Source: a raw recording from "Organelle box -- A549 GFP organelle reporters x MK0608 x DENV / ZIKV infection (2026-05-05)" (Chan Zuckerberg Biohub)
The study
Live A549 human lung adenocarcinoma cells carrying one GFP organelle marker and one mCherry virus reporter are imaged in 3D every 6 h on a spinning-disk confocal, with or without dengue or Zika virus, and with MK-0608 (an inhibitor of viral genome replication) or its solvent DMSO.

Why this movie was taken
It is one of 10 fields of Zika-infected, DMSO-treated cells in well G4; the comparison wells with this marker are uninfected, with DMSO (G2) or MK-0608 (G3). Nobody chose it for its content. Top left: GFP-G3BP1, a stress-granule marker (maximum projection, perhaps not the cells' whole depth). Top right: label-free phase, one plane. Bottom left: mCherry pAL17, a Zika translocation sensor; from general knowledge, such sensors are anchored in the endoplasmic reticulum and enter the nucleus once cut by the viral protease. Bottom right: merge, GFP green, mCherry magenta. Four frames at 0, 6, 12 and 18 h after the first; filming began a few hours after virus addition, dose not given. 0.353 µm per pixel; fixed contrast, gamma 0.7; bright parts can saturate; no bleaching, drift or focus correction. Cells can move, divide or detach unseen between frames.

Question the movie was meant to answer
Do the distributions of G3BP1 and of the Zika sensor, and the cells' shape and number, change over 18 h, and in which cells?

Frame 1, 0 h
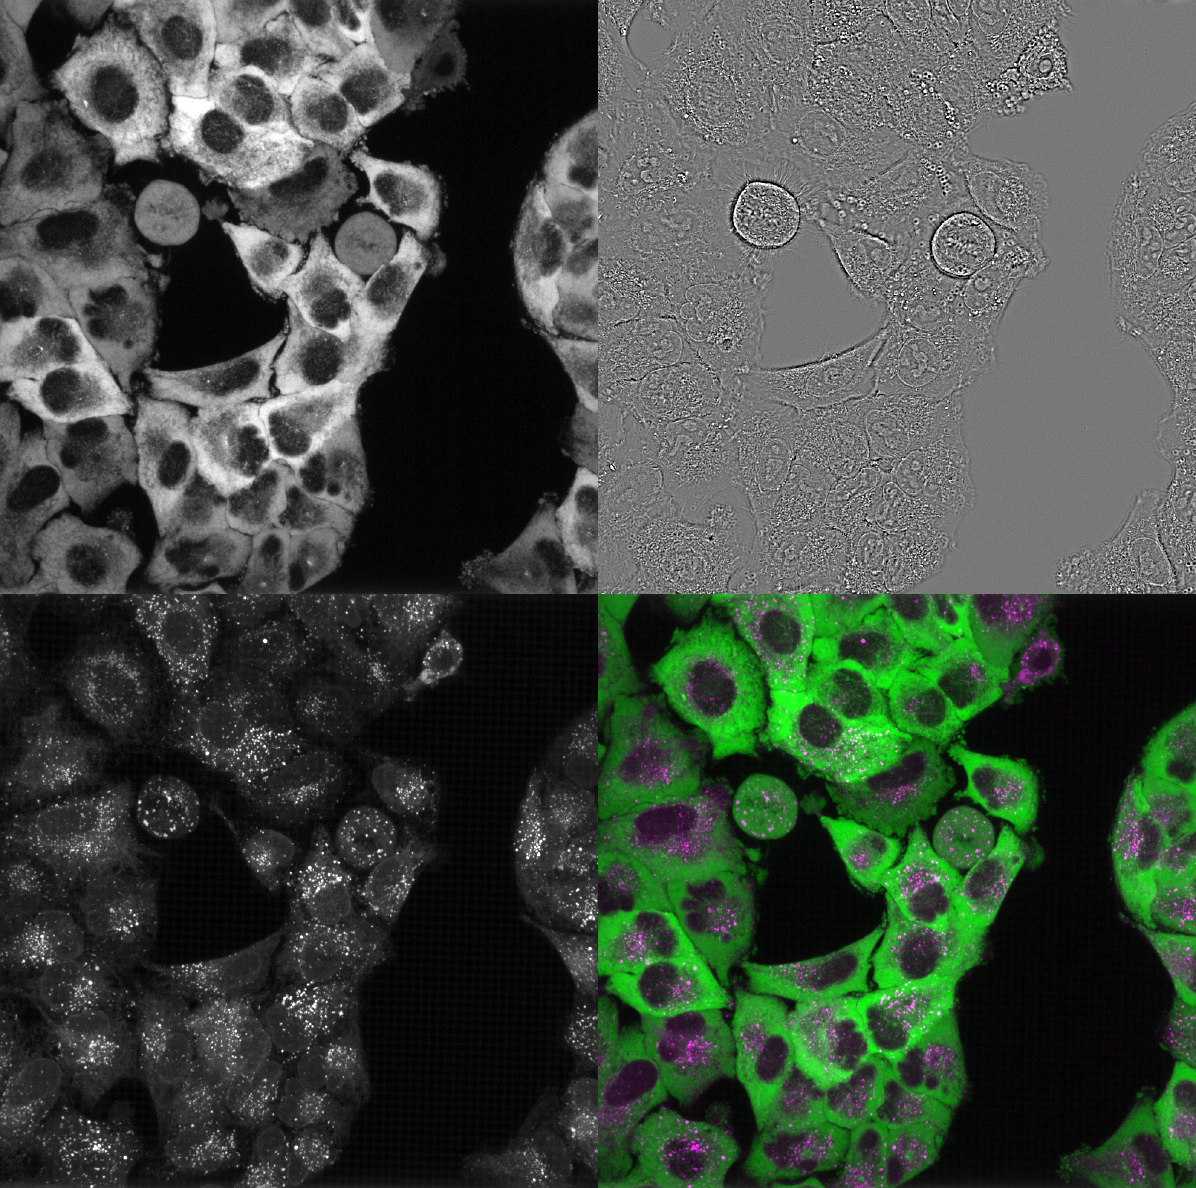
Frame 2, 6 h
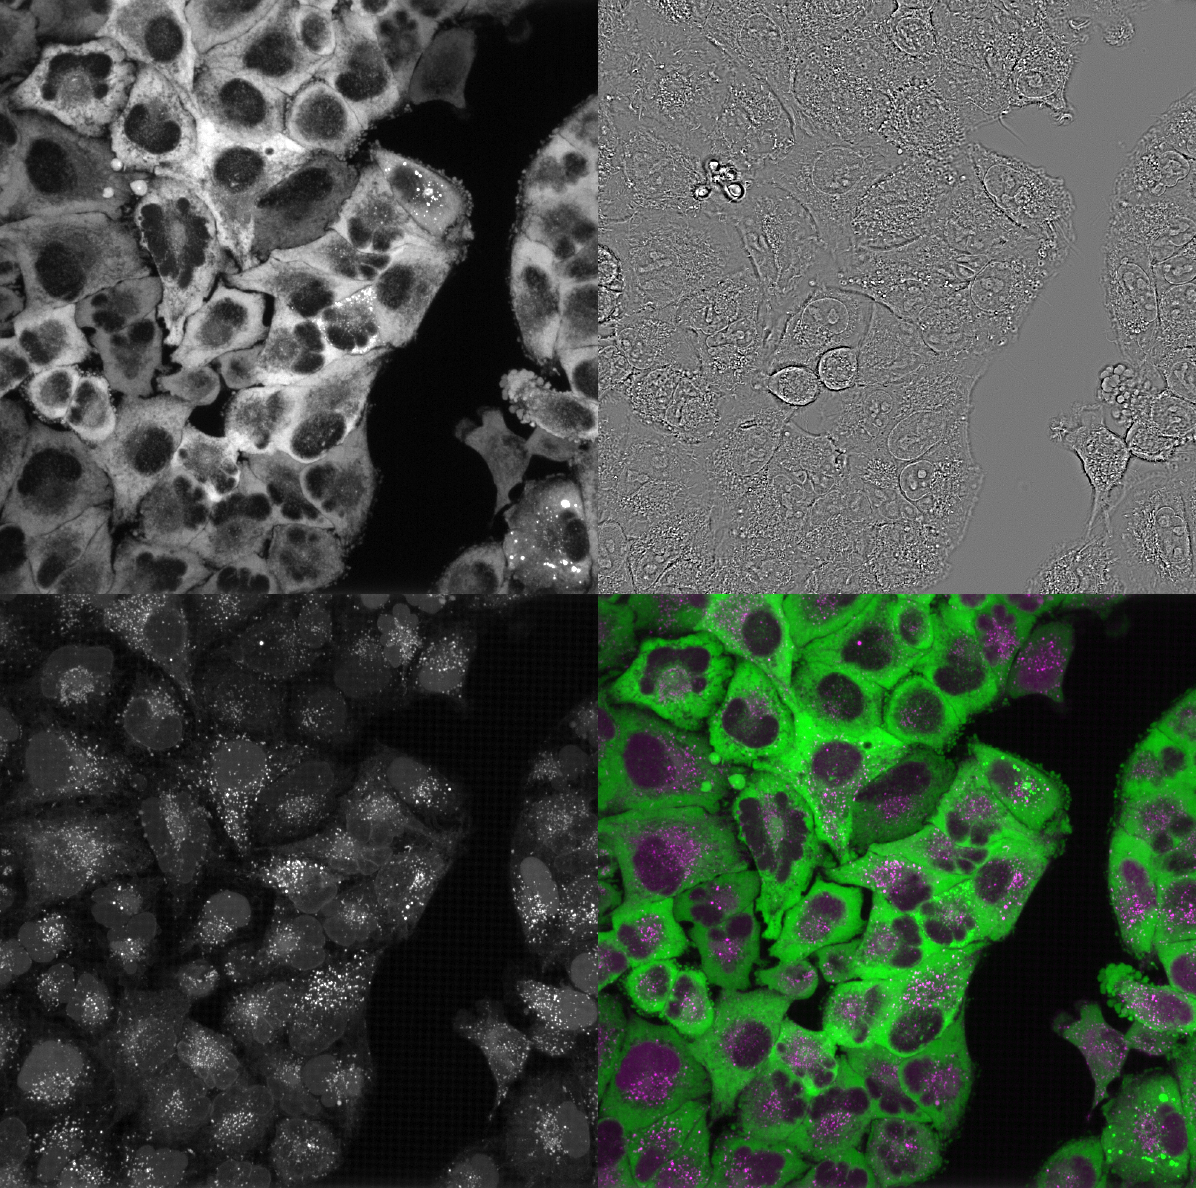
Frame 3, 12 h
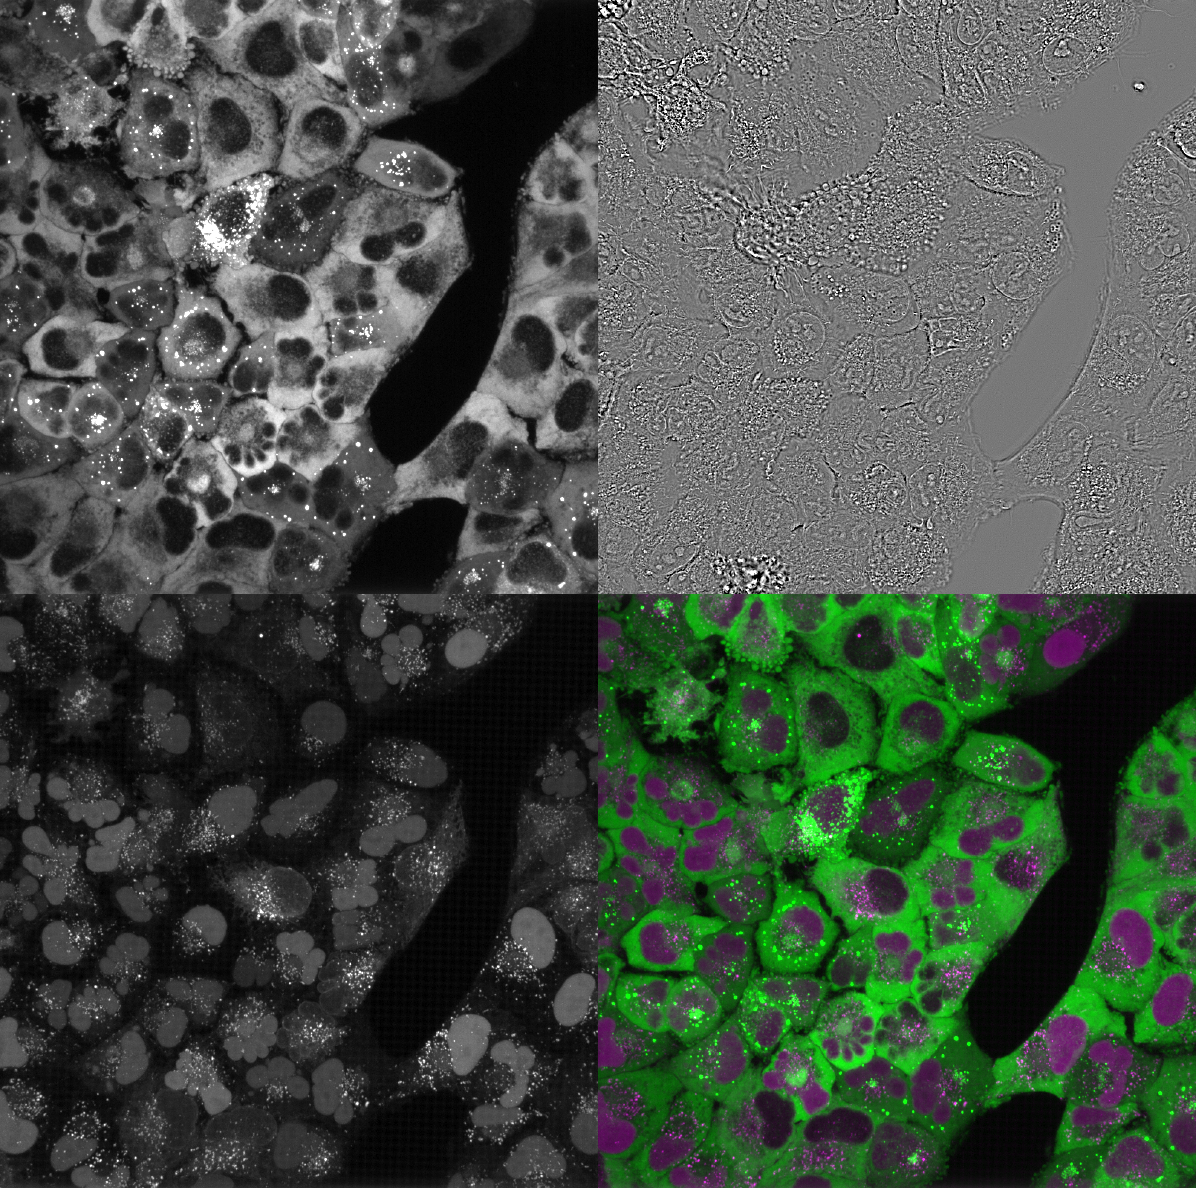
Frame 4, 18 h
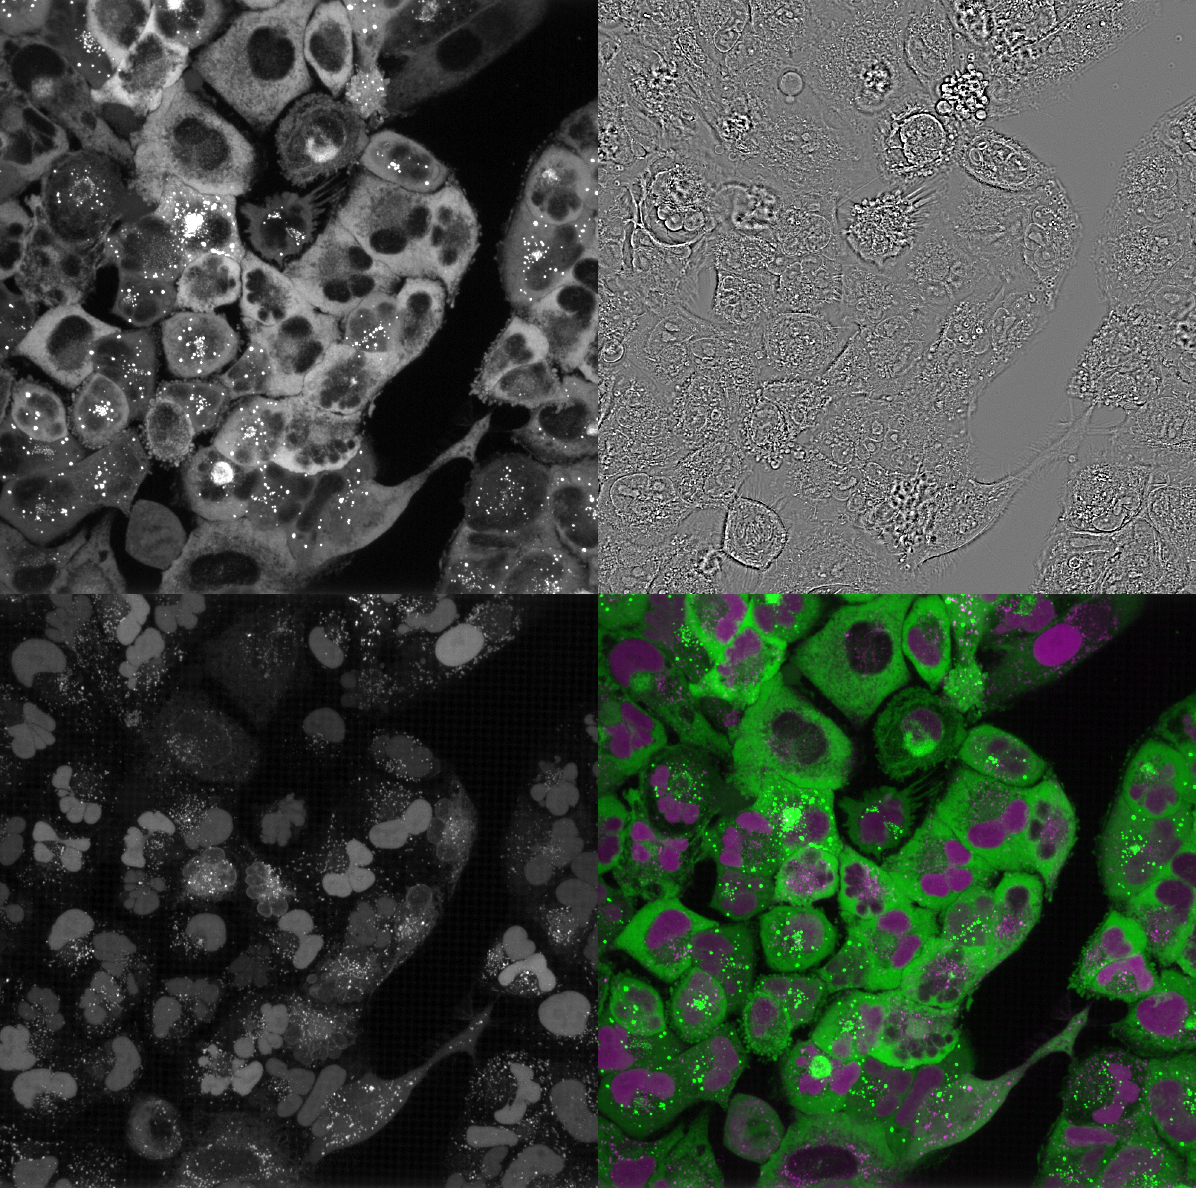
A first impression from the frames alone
A mitotic cell may have exited without dividing, leaving one large cell with a single scalloped nucleus. Frames: at 0 h this cell is round, with G3BP1 throughout. At 6 h nearly the same place, relative to the dim neighbour, holds one large ragged cell whose sensor-poor nucleus has a continuous scalloped outline and a central zone containing G3BP1. No obvious pair of daughters adjoins it. The second mitotic cell's former position also holds cells with strongly lobed nuclei. Established knowledge: envelopes that re-form around poorly gathered chromosomes after slippage or failed cytokinesis give lobed or ring-shaped nuclei. Inference: faulty mitotic exit could be a source of this field's lobed nuclei, independent of Zika protease, and would fit their presence in uninfected wells. The notes recorded lobing but proposed no origin. The 6 h gap leaves identity uncertain, and the small pair by the gap could be this cell's daughters after movement.

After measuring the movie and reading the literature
One dividing cell may have failed to split
A lung cancer cell seen mid-division had, six hours later, a large cell with two knobbly nuclear halves near its place, so it may not have split; this is one unresolved case, and whether failed divisions make the field's lobed nuclei is not shown.

Two cells are in mitosis at the start of filming. The left one has a radius of 11.6 µm and G3BP1 throughout. Six hours later a large ragged cell lies 10 µm away, with only 1-3 px of stage drift. This part of the observation is seen.

The nucleus was called single, continuous and sensor-poor. At a strict threshold there are two elongated masses, 150 and 136 µm², around a central zone with G3BP1 and dense sensor puncta; they join at twice the nuclear floor. The bands hold about twice the sensor of most cytoplasm. A maximum projection cannot separate two nuclei, a horseshoe, a ring or even overlapping cells.

Identity is the weak point. In five clear divisions and the field's second mitotic cell, the daughters' midpoint stayed within 5.5-21.5 px of the parent. The scalloped cell lies 29.7 px from the mitotic cell, outside that range. Ordinary division into this cell and its neighbour gives 29.5 px, a tie. Two points favour failure: the neighbour's nucleus is much smaller, and another cell with an oval nucleus can account for the extra cell by dividing (9.5 px). The small rounded pair is 172 px away, so it is an unlikely pair of daughters. Failed cytokinesis is my best reading of this one cell, at about 45%.

The wider proposal, that faulty exit makes this field's lobed nuclei, is not shown. It needs short-interval tracking and DNA content, neither available. The test that could be run was whether followed daughters are more lobed than other nuclei in the same frames. They are not: median solidity 0.89 for 8 daughters, 0.87 for 156 others, p=0.24, though segmentation is imperfect. By eye each of five pairs, four of them uninfected, includes a bilobed or notched nucleus, so such a shape does not by itself mark a failed division. Lobed nuclei are present without virus, so Zika is not required for their presence. Their origin is untested.

The record has no paper. In the nearest paper opened, slippage deforms nuclei in RPE-1, BJ and HCT116, while cytokinesis failure and ordinary division do not. In these A549 fields irregular nuclei are the background, so that criterion cannot be used here. Zika gives multilobed nuclei in neural progenitors, less in other lines; cytokinesis regression and toroidal nuclei are known. What remains is one possible case of a known kind: 1 of 2 mitotic cells here, 0 of 5 clear divisions elsewhere.

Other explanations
(a) Ordinary but unequal division into scalloped cell and (155,125), with (110,92) becoming (75,90): about 20%. FOR: proximity; 29.5 px, equal to the failure reading. AGAINST: unequal nuclei (286-420 versus 216-245 µm²); (110,92) to (75,90) would need a 38 px shift and a change from solidity 0.96 to 0.61. (b) Slippage with one horseshoe or ring nucleus: about 15%. FOR: near-contact at one tip; slippage deforms nuclei (PMC13672370). AGAINST: two masses; equally low solidity in (75,90), 0.61. (c) An unrelated, already polyploid, moved-in or overlapping cell: about 20%. FOR: cells move, the gap closed, and the displacement is outside the control range. AGAINST: no clear alternative fate; the small rounded pair is 172 px (61 µm) from the mitotic cell but 16 px from a 0 h cell at (230,375), a likelier parent. (d) Stage drift or saturation: unlikely (1-3 px; 0.2% saturated pixels at 0-6 h). PROJECTION: yes, a maximum projection could make overlapping cells look like one, hide a border, or split or join nuclear lobes; the phase plane showed no clear border but does not exclude one. (e) Zika-caused mitotic failure: not testable with n=1.

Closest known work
NEAREST: PMC13672370 (passages read): in RPE-1, BJ and HCT116, induced slippage gives deformed tetraploid nuclei, whereas cytokinesis failure and canonical division keep nuclei regular. Same: tests the proposed origin. Differs: other lines; here the 156 other nuclei scored, in uninfected and infected A549 fields, are already irregular (median solidity 0.87), so shape cannot identify slippage.
PMC9093132 (passages read): Zika gives multilobed nuclei with mitotic abnormalities in human neural progenitors, much less in U-2 OS, Vero and HEK293. Differs: neural cells, virus-dependent.
PMC4891019 (passages read): time-lapse of cytokinesis regression giving binucleate cells in RPE-1 and a lung cancer line with chrysotile. Same outcome, other cause.
PMC10822581 (passages read): toroidal nuclei in 80% of screened lines. Differs: a ring is not resolved here.
PMC13761373 (abstract only): blebs typically form within 12 h after mitotic exit.
LEFT AS NEW: nothing beyond one possible instance in Zika-exposed A549.

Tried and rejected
My first draft held that lobing is post-mitotic (about 70%); the solidity comparison did not support it and it is withdrawn. That test is weak: 8 of 10 daughters scored, selected by eye, segmentation from G3BP1 exclusion with visible errors, and the other nuclei may include recent daughters. Phase registration gave meaningless shifts. G3BP1 level as a lineage fingerprint: daughters had 0.8-2.4 times the mitotic level, too loose. Whole-field segmentation picked up borders and gaps, so no infected-versus-uninfected rate is given. Solidity of the scalloped cell (0.66) includes false area. Its fate at 12 h could not be followed.

